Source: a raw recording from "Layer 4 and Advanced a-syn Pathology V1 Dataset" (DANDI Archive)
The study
Alpha-synuclein preformed fibrils, which seed Lewy-like aggregates, were injected into mouse primary visual cortex (V1), and neuronal calcium was later imaged there in vivo: layer 4 at 3-6 months, and another mouse line at about 11-13 months.

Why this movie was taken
It is one of many runs collected to follow V1 activity after injection, not chosen for its content. It is a spontaneous run (no visual stimulation run is indicated) in live Scnn1a-Cre:GCaMP8s mouse 1151, 6 months after injection; whether it received fibrils or was a control is not stated. Two-photon imaging shows GCaMP8s, mainly in layer 4 excitatory neurons, brighter when they fire; it does not label aggregates. Left: fluorescence, fixed contrast. Right: the same field as dF/F over each pixel's 30th percentile in this clip, black 0% to white +84%; speckle is noise, embossed edges are motion. The 150 frames cover 0-59.6 s, 0.4 s apart, each averaging 4 raw frames (10 Hz), from raw frames 1889-2488 of 3000, so 0 s is not the run's start. Brief events are blurred by averaging and steady brightness is hidden on the right. Frames were rigidly aligned (up to 1 px), resized and smoothed; no bleaching correction. No spatial scale; orientation may be rotated or mirrored.

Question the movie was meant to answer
Which neurons in this field change in calcium without a visual stimulation run, when, how strongly, and do any change together?

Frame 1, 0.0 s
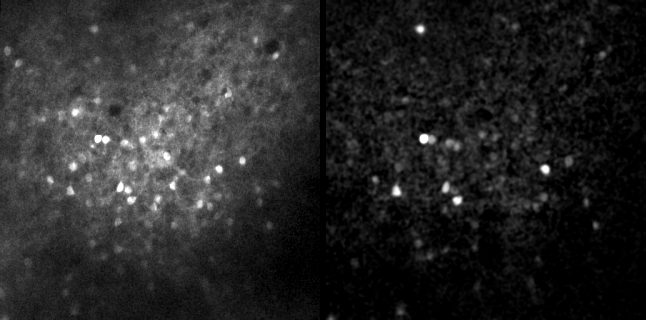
These are layer 4 excitatory neurons, mostly, in the visual cortex of a live mouse. Layer 4 is the main thalamic input layer of V1; its excitatory cells receive thalamic drive and strong recurrent and inhibitory input, then pass activity largely to layer 2/3. When a cell spikes, calcium enters through voltage-gated channels and binds GCaMP8s, so its soma brightens quickly and fades more slowly as calcium is cleared. The haze between somata is probably labelled dendrites and axons plus out-of-focus cells, and the round dark gaps are probably blood vessels. With no visual stimulation run, the recording probes ongoing activity, which thalamic input, recurrent circuits and behavioural state can all shape. Aggregates are unlabelled and this animal's treatment is unstated, so pathology cannot be read from it.

The population is now sparsely active: about half a dozen scattered somata stand well above their own low-activity level, while most stay near it. In one touching pair, one neuron is at the display ceiling and its neighbour is raised by about 50%, through its own activity or spillover of light. Several somata bright in raw fluorescence show little dF/F, so their brightness reflects steady indicator or calcium levels rather than a current rise. One frame cannot show whether the raised cells began together.

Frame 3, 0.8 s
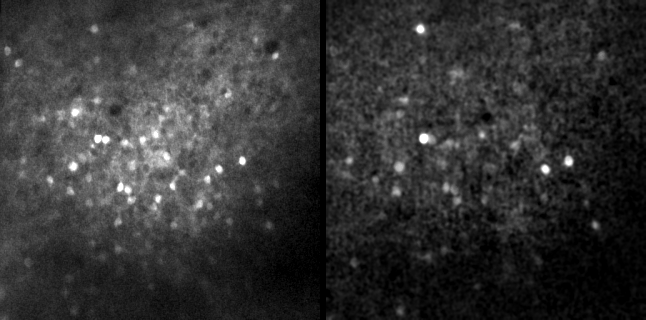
The active set is turning over cell by cell. Three somata that began high, the triangular one and two close together below the touching pair, all fade by 0.8 s but at different rates: the lower of the two close somata and the triangular one lose a third to nearly half of their signal, while the other loses only about a fifth. Their spiking has probably slowed, leaving calcium to be pumped out and GCaMP8s to release it. Because their falls differ and their onsets precede the clip, nothing shows that they fired together.

Meanwhile, one neuron beside a persistently active cell climbs stepwise to a strong signal, and another near the fading triangular soma rises more modestly, so both probably fired more. The brighter member of the touching pair, its distant counterpart and the active cell beside the riser stay at or near the display ceiling, consistent with continued firing, though changes above +84% would be hidden.

By 0.8 s the haze between somata also lifts slightly across much of the field. This could be shared activity in dendrites and axons, but slight tissue movement could contribute.

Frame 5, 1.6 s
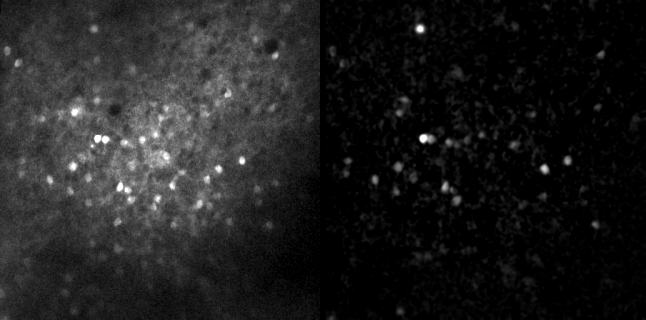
The shared signal between the somata collapses while a small set of neurons stays active. The haze that had lifted by 0.8 s falls at 1.2 s and is near baseline by 1.6 s, a pace that fits calcium clearing from many dendrites and axons after a brief, weak rise in network activity. A small shift of the tissue in depth could also lower it, so synchrony is not proven.

The brighter member of the touching pair and its distant counterpart hold at or near the display ceiling, so they probably keep firing. The late riser fades to a moderate level, as if its burst had ended and calcium were being cleared, while its active neighbour weakens less. One soma to the left of the main cluster looks more distinct by 1.6 s only because the haze around it has gone: its own signal has stayed near 30% since the start, so it is steadily raised rather than newly firing. Other modest declines may partly reflect loss of haze light mixed into the somata.

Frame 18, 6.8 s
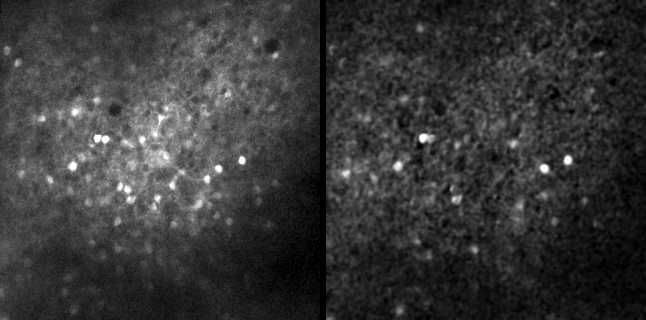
The long-active cells separate in their timing. The bright member of the touching pair drops to a moderate level by 4.0 s, while its distant counterpart fades steadily and is weak by 5.2 s, so their firing has probably slowed and calcium is being cleared. The late riser and its neighbour to the right of the cluster instead strengthen together by 4.0 s, fall back by 5.2 s and are strong again at 6.8 s. This hints at shared input, though two rises are too few to show it. Elsewhere, one soma near the right edge and another beside a moderately active cell below the pair both peak at 5.6 s although they lie far apart. One coincidence may be chance, so it is only weak evidence for common drive.

At 6.4-6.8 s the haze lifts across the whole field, to about 15% on average, and thin processes become visible. The somata and gaps stay in register and about as sharp as before, so the rise is best explained by calcium in many dendrites and axons, near and below focus, probably during a brief spell of wider network activity or arousal. A small depth shift could add to it.

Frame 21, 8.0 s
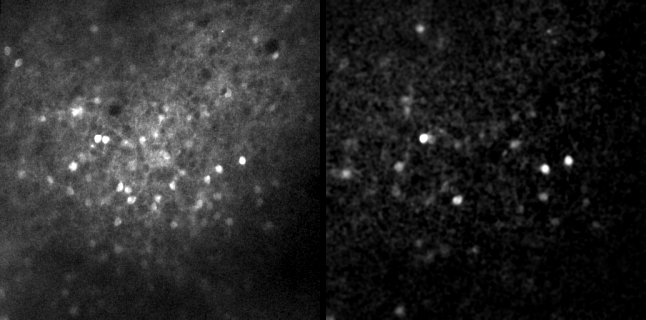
The broad rise was short-lived, while a few neurons keep firing through it. The haze stays high until 7.6 s, then drops sharply at 8.0 s. Because it rose and stayed up while the tissue held its position, calcium in dendrites and axons probably accounts for most of it, and clearance within a second or so for its fall. The tissue does move sideways slightly at 7.6 s, when the thin processes fade, so a little refocusing may contribute.

The late riser and its neighbour stay strong together throughout, as does the bright member of the touching pair, which has recovered from its dip at 4.0 s. Such persistence through the haze drop suggests continued firing.

One neuron below the pair climbs to a strong signal by 7.6 s and holds much of it at 8.0 s. The distant counterpart near the top of the field, weak since about 5 s, rises again as the haze falls; both probably fired. The soma below and to the left of the pair does the reverse, peaking around 6.8-7.6 s and then fading. Spiking thus remains sparse, with cells on individual schedules.

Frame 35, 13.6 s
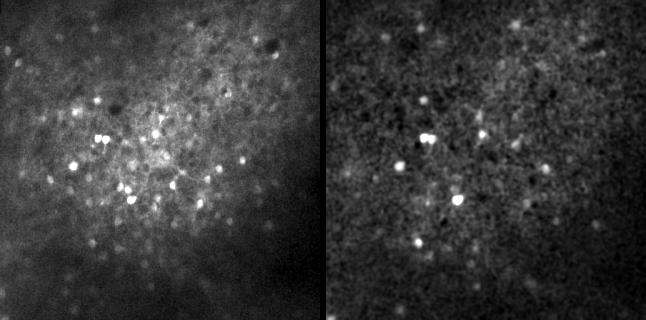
The active set turns over again, and the right-hand partners separate. They stay active together through 10.0 s, but by 13.6 s the outer cell is nearly back to its low level while the inner remains moderately to strongly raised, so any shared input does not fully set their firing.

The soma below and to the left of the touching pair fires again, strong by 10.0 s, and stays high. A soma above the pair brightens by 10.8 s and persists, while one to the pair's right and another low in the field strengthen over 12.8-13.6 s. The pair's weaker member reaches the ceiling beside its partner at 13.6 s, which favours its own firing over spillover alone. The strong cell below fluctuates, lowest at 12.4 s, then jumps to the ceiling at 13.6 s.

Between 10.0 and 10.8 s the pair and the right-hand partners weaken together over two frames, then largely recover by 11.6 s. So gradual a shared dip suggests a brief lull in drive, although six cells are not the population. The haze then builds to about 16% at 13.6 s without the somata shifting or blurring, so many dendrites and axons are probably active with these bursts.

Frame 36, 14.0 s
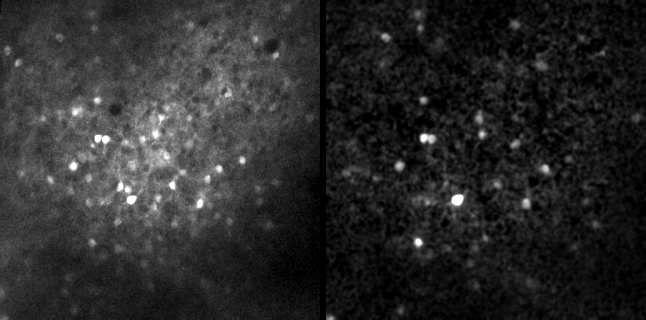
The shared rise halves within one 0.4 s step while individual neurons go their own ways. The haze drops from about 16% to 8% at 14.0 s and the thin processes fade with it, while somata keep their places; this fits calcium clearing from dendrites and axons, since GCaMP8s can follow a fall of this speed.

The strong cell below the touching pair, the soma low in the field and the pair's brighter member remain strong, consistent with continued firing. The right-hand inner cell also holds its moderate signal. Two somata, one to the lower right of the cluster and one nearer its centre, each rise by more than ten percentage points while their surroundings dim, and a soma near the upper left strengthens to about 45%; all three probably fire.

The pair's weaker member dims from the ceiling to about 65%, with the soma to the pair's right and the one below and to its left. Each falls by more than the haze around it, so slowed spiking is the likelier cause. The weaker member falls while its partner stays near the ceiling, which supports separate firing, though changes in a cell at the ceiling would be hidden.

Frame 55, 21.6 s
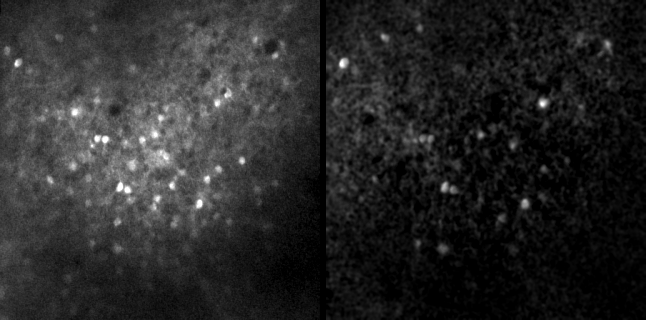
The active set turns over almost completely, first by separate firing and then across a real shift of the tissue. The strong cell below the touching pair stays at the display ceiling through 16.8 s, then fades to a weak signal by 19.2 s, and the soma low in the field declines sharply from 16.4 s; their firing has probably stopped and calcium is being cleared. Two cells just above the fading strong cell take separate turns, one peaking around 16.4-16.8 s and the other around 19.2 s, so close neighbours need not fire together. A cell in the upper right flares at 16.8 s, and the right-hand inner cell weakens after 17.2 s.

The soma to the pair's right fires strongly at 18.4-20.4 s, and the pair's members become equally bright at 20.4 s.

Between 20.4 and 21.6 s many somata dim together, including the pair, while others brighten and the fine texture of the field changes. This is the clearest sign so far that the imaged depth has moved, so the pair's loss cannot be read as silencing. Two widely separated somata, one at the far left and one beside the cell that flared in the upper right, are newly strong from 20.8-21.2 s; they probably fired, though the shift could have helped bring them into view.

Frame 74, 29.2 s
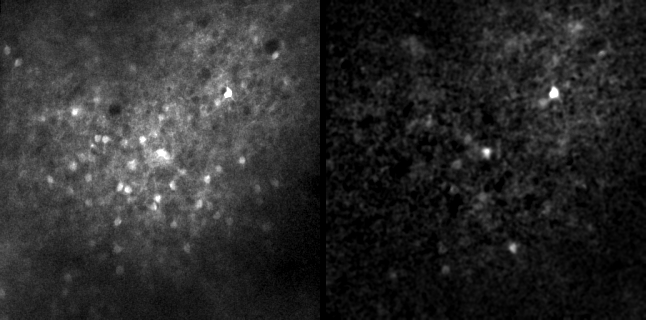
Activity narrows to a few neurons, and one of them fires in two apparent bouts. Beside the upper-right soma that was strong at 21.6 s, an adjacent cell begins rising at 22.0 s, reaches the display ceiling by 24.0 s, falls to a modest level by 26.8 s, jumps back at 27.2 s and is at the ceiling again at 29.2 s. Renewed spiking after partial calcium clearance would explain this. The first soma stays strong through 24.0 s but only modest afterward, so the two overlap without sharing the second strong rise; some of its residual signal may be spillover.

A soma near the upper left fires a short burst, peaking at 22.0-22.4 s and mostly gone by 23.2 s. The far-left soma fades after 22.8 s, and the two close somata below the touching pair fade by 25.6 s, probably as firing slows. A central soma instead strengthens from 26.0 to 29.2 s, and one low in the field joins from 28.0 s, so both probably fired.

The haze flashes for a single frame at 24.0 s, to about 11%, and is lowest at 24.8-25.2 s. So brief a rise fits a short volley in many dendrites and axons, though movement cannot be excluded. The adjacent cell's slower fall and its return at 27.2 s do not follow it.

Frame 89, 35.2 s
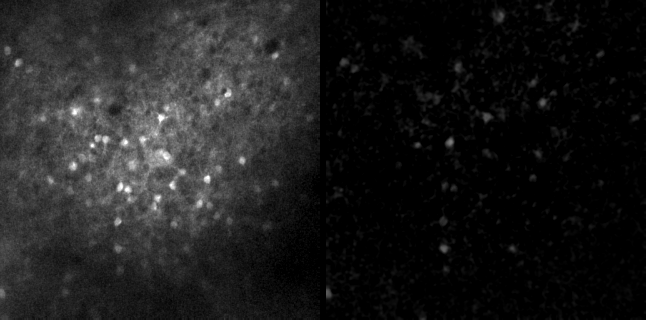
The upper-right neuron ends its second bout: it holds at the display ceiling through 32.0 s, drops by 33.2 s and is nearly gone by 35.2 s, as expected when spiking stops and calcium is cleared. Its close neighbour strengthens at 32.0-33.2 s and outlasts it, so this renewed signal is not just spillover and probably reflects its own firing.

The central soma fades gradually, as does the one low in the field, while others take over. By 33.2 s a soma left of centre, another below it, one near the right edge and one low on the left are all distinct. The right-edge cell is already weak at 34.4 s, whereas the left-of-centre cell is strongest then and only moderate at 35.2 s.

The haze rises around 32.0-33.2 s, with embossing at 33.2 s that indicates movement, so the four somata distinct at that moment need not share a cause. It then sinks by steps over 34.0-35.2 s, after the tissue has steadied, which fits calcium clearing from dendrites and axons. A triangular soma brightens modestly as the haze falls; it may have fired weakly.

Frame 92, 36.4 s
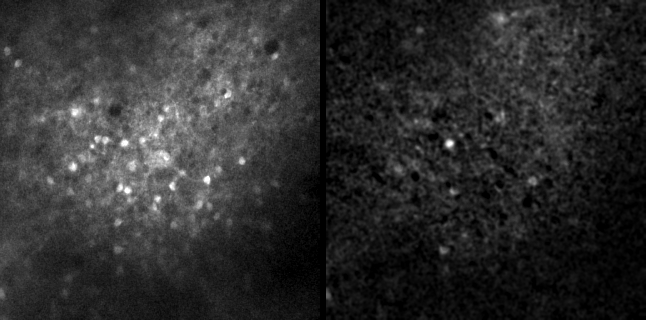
One neuron fires a fresh burst as a field-wide signal jumps. The left-of-centre soma, the one that peaked at 34.4 s, stays moderate through 36.0 s and then brightens sharply at 36.4 s, in raw fluorescence as well as dF/F. Its step of nearly 40 percentage points is far larger than the haze's, which averages 10%, so spiking is the likeliest cause. The soma in the upper-right pair loses its distinct signal by 36.0 s, as its firing probably slowed, though movement may contribute. The soma low on the left persists only weakly.

The haze recovers slightly from 35.6 s, then jumps across the field at 36.4 s. Several somata, including the triangular one, now look like dark spots in dF/F. Their loss began at 36.0 s, with a small sideways shift of the tissue and before the haze rose, so it is not evidence that the haze itself is a depth change. The fluorescence between cells rises nearly everywhere by a similar fraction, which instead fits calcium in many dendrites and axons around cell bodies that stay quiet. That this neuron fires within the same 0.4 s suggests it may share the network's drive.

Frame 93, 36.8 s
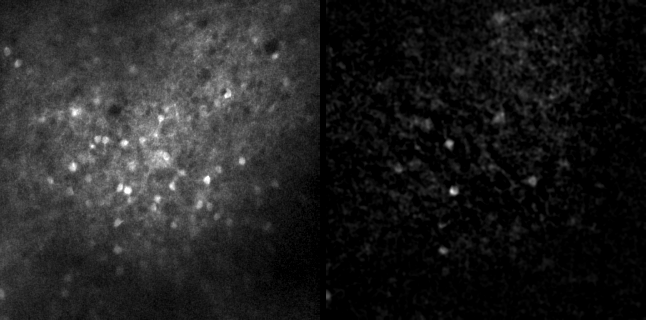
The field-wide rise is largely gone within 0.4 s, probably as calcium clears from many dendrites and axons after a brief volley. The haze drops from about 10% to 3% while the tissue holds its position and fine structure, so movement is an unlikely main cause. The dark spots at many somata fill in because their surroundings dim. A faint thin process still crosses the area right of centre.

The left-of-centre soma falls from strong back to moderate, by more than the haze alone, as expected after a short burst whose calcium is being cleared.

A soma below it does the opposite, brightening strongly as the haze falls and in raw fluorescence too. It probably fired, although it was a lopsided crescent at 36.4 s, so refocusing may account for part of the rise. Its rise one step after the left-of-centre cell shows that neighbours joining the same episode need not fire together. The soma to the right of the cluster and the one low on the left hold their modest signals.

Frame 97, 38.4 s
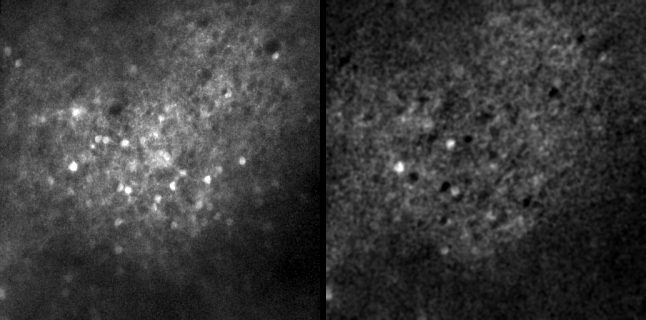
Two neurons fire fresh bursts as field-wide activity rises again. The left-of-centre soma nearly vanishes at 37.2 s and rebounds at 37.6 s, by far more than the haze around it, then stays strong. A burst followed by clearance and a second burst explains this better than motion, and both bursts start in the same frame as a haze rise. The soma on the left side of the cluster, which was active early in the clip, starts at 37.6 s from almost nothing at 37.2 s, is strong by 38.0 s and near the display ceiling at 38.4 s, brightening in raw fluorescence too. That climb far outpaces the haze, so calcium entry during spiking is the likeliest cause.

The haze falls further at 37.2 s, then climbs to about 17% by 38.4 s, again probably from calcium in many dendrites and axons. Dark spots return at several somata, but in raw fluorescence these somata are almost unchanged: they are quiet cells that stay near their resting level while the processes around them brighten. The soma below the left-of-centre cell keeps its moderate signal, and its immediate neighbour is one of the quiet cells.

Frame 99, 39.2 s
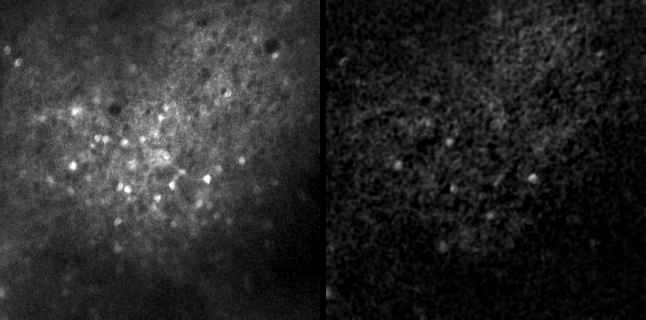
One neuron on the right side of the cluster probably fires as the shared signal around it collapses. Its soma has no distinct dF/F signal at 38.4 s, becomes modest at 38.8 s and is the strongest cell at 39.2 s, slightly brighter in raw fluorescence too. Because it climbs against the falling haze, calcium entry during spiking fits best, though refocusing could add to the last step.

The left-side neuron declines from its 38.4 s peak to moderate, probably as firing slows and calcium is cleared. Part of that drop is shared, since the left-of-centre soma and the one below it also hold up or brighten at 38.8 s and then dim with the haze.

The haze stays high until 38.8 s and falls by more than half within one 0.4 s step. The tissue shifts sideways slightly in the same step, but a shift that small would not dim the whole field, so activity in dendrites and axons has probably subsided together with several of the somata.

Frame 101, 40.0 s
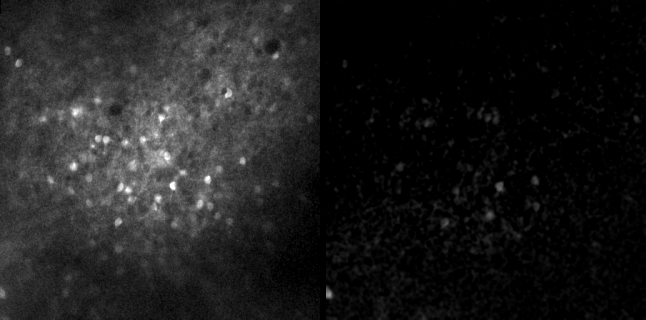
The right-side neuron's rise proves brief: its soma falls from strong at 39.2 s to near its low level by 40.0 s and dims in raw fluorescence too. This fits a short burst followed by calcium clearance, although the tissue is also shifting slightly. The left-of-centre soma, the one below it and the left-side neuron fade over the same 0.8 s, by more than the haze in each case, so their firing has probably slowed together.

A soma just left of the right-side neuron emerges weakly at 39.6 s and stands out at 40.0 s while the haze falls. Its own fluorescence barely changes, so it may simply be unmasked as its surroundings dim. A soma at the lower-left edge also strengthens, where movement into view could contribute.

The haze drops to or below its low level across most of the upper field but less so below. The dendritic and axonal signal therefore seems to subside unevenly, although small movements could add to the pattern.

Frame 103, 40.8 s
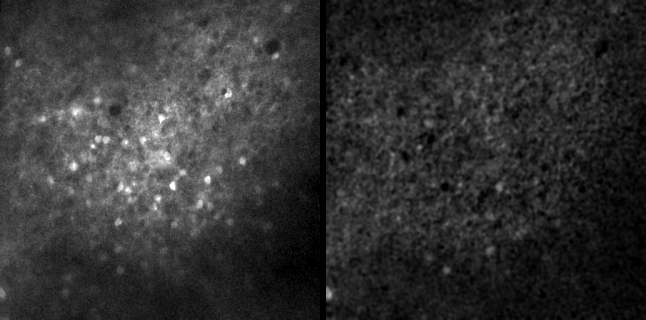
No neuron shows a clear new burst here; the main change is another field-wide rise, probably from calcium in many dendrites and axons. The haze recovers only patchily at 40.4 s, mostly on the left and below, then jumps to about 12% across the field at 40.8 s. The fluorescence rises by a similar fraction almost everywhere, and the cells and processes stay in register. Several somata on the left and in the cluster look dark in dF/F, but their raw fluorescence does not fall: they stay quiet while the tissue around them brightens. The dark edge of the upper-right vessel-like gap likewise hardly changes, as expected of a place with little indicator. A small depth shift cannot be excluded, but nothing here requires it.

In layer 2/3 of mouse V1, stimulus-independent fluctuations of such tissue signal are coherent over at least 200 µm and far more correlated than somata are (PMC5519560), so a shared rise with few firing cells is not surprising.

The soma just left of the right-side neuron holds its signal and barely exceeds the haze at 40.8 s, so whether it fired remains unresolved. Two or three small somata low in the field emerge in both raw fluorescence and dF/F at 40.8 s; they may join the activity.

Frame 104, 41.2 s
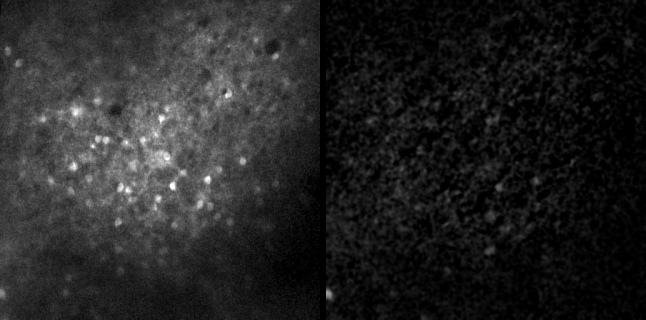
The field-wide rise again collapses within 0.4 s, probably because a brief volley in many dendrites and axons ends and their calcium is cleared. The haze drops from about 12% to 4%. The dark spots at the left and cluster somata fill in because their surroundings dim, not because those cells change, and the edge of the upper-right gap loses its contrast for the same reason. The neurons themselves were mostly quiet through the episode.

The small somata low in the field now separate: one nearly vanishes with the haze, while another keeps a modest signal. That persistence makes some real calcium elevation in the second more plausible, without proving it fired. A soma right of the cluster centre also holds a modest signal, and one farther right emerges weakly, but movement could account for so small a change. The lower-left edge soma stays raised, probably from continued activity or slow calcium clearance, though movement at the edge remains possible.

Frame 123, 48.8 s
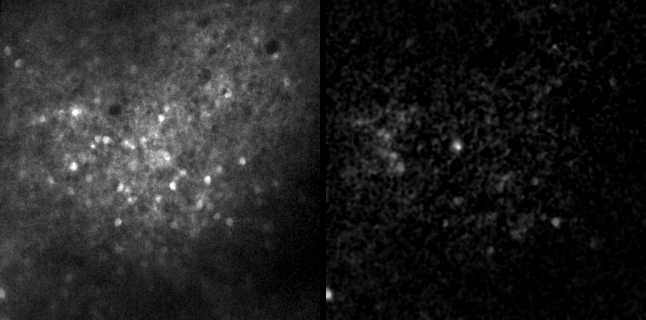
Three neurons in the cluster fire in overlapping bursts, and one of them then fires again alone. A soma on the left side, one at the cluster's lower-left margin and a more central one all begin to rise at about 45.2-45.6 s and are raised together by 46.4 s. They then diverge: the left one is still strong at 47.6 s, when the haze has collapsed, and only modest by 48.8 s; the lower one is weak by 48.8 s; the central one is almost gone by 48.0 s. Persistence through the haze drop, followed by decay, fits bursts and calcium clearance. The central soma then brightens again at 48.4-48.8 s, in raw fluorescence too, and is the cluster's strongest cell. Shared drive may have started the first episode, but it does not explain the second.

The haze falls very low by 42.8-44.8 s, rises with embossing at 46.4 s and drops again by 47.6 s, so movement continues. The triangular soma's moderate rise at 44.8 s, when the haze is lowest, could be refocusing. One soma low on the right keeps a modest signal from 42.4 s onward, suggesting some sustained activity. The lower-left edge soma weakens and recovers partly with the haze, so edge movement now looks more important there.

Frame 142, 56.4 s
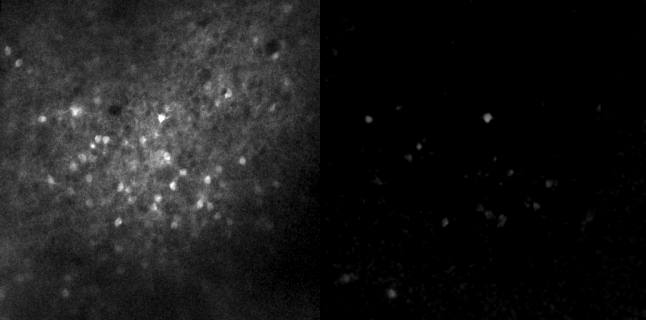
One neuron at the left end of the cluster fires the clearest burst of this interval. Its soma shows no distinct dF/F signal at 51.2 s, jumps at 52.0 s, is at the display ceiling by 52.4 s and near it through 54.0 s, then decays over the next two seconds to modest at 56.4 s. It brightens strongly in raw fluorescence while the haze is at its lowest, so spiking followed by calcium clearance fits far better than spillover. Its onset coincides with a second lasting shift of the tissue, near 52 s, in which many somata and the haze dim together. That general loss is therefore probably partly a change of depth, but its smooth decay afterward is not.

Just before, at 50.0-50.4 s, a set of neurons on both sides of the cluster rises with the haze: the left-side soma strongly, two right-hand partners, one below the touching pair and one low on the left more modestly. The tissue is steady then and most of them exceed the haze, so a brief shared activation is plausible. The central soma, strong at 48.8 s, is only faint by then, which supports a brief burst.

At 56.4 s the triangular soma becomes moderately bright while the haze is low. A similar haze low at 52.8 s barely raised it, so it probably fired, with refocusing adding to the rise.

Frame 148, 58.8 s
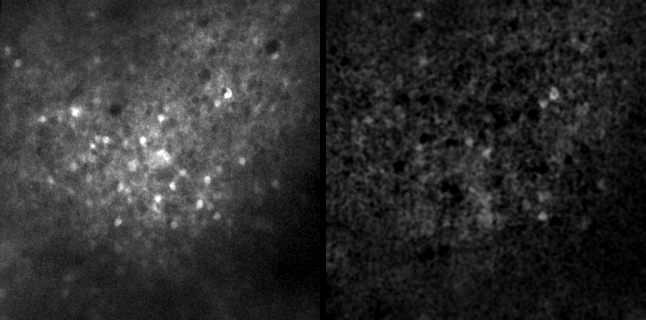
The triangular neuron's activity winds down, probably as spiking slows and calcium is cleared. Its soma is still bright at 56.8 s and declines to modest by 58.4 s, even as the haze begins to build. That supports the earlier reading of real firing.

A soma at the cluster's lower right, weak through 58.0 s, becomes moderate at 58.4 s and holds, so it may have fired. Two close somata to the right of the triangular cell are the upper-right neighbours that were active earlier in the clip; they flicker from 57.6 s and strengthen at 58.8 s, one as a ring. Each gains several times more than the haze around it, so both have probably begun firing again. A soma near the top keeps a modest signal from 57.6 s.

The haze builds from 57.6 s, strongest in the lower cluster by 58.4 s, and jumps to about 10% across the field at 58.8 s. The tissue is steady throughout, and the somata that look dark in dF/F do not dim in raw fluorescence, so the rise probably comes from calcium in many dendrites and axons around quiet cells.

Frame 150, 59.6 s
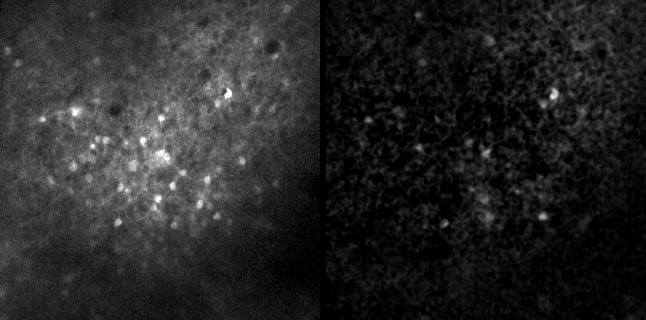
The upper-right neuron that fired long bouts earlier fires once more as the shared signal falls. Its soma, a modest ring at 58.8 s, becomes the strongest cell by 59.2 s and holds at 59.6 s, with brighter raw fluorescence, while its close partner stays modest. Rising against the haze supports real calcium entry, though refocusing may enlarge it. As before, the two neighbours become active together but to different degrees.

The cluster's lower-right soma keeps its moderate signal, favouring continued activity. A diffuse patch in the lower cluster also outlasts the haze, so local dendritic and axonal calcium or out-of-focus cells may contribute. A soma at the cluster's lower left emerges only at 59.6 s and was already bright in raw fluorescence, so refocusing could explain it.

The haze drops from about 10% to 6% by 59.2 s with no sign of tissue movement, as expected when calcium in dendrites and axons is cleared. The clip ends with firing sparse among somata and no convincing population-wide burst, despite repeated shared rises in the tissue between them.

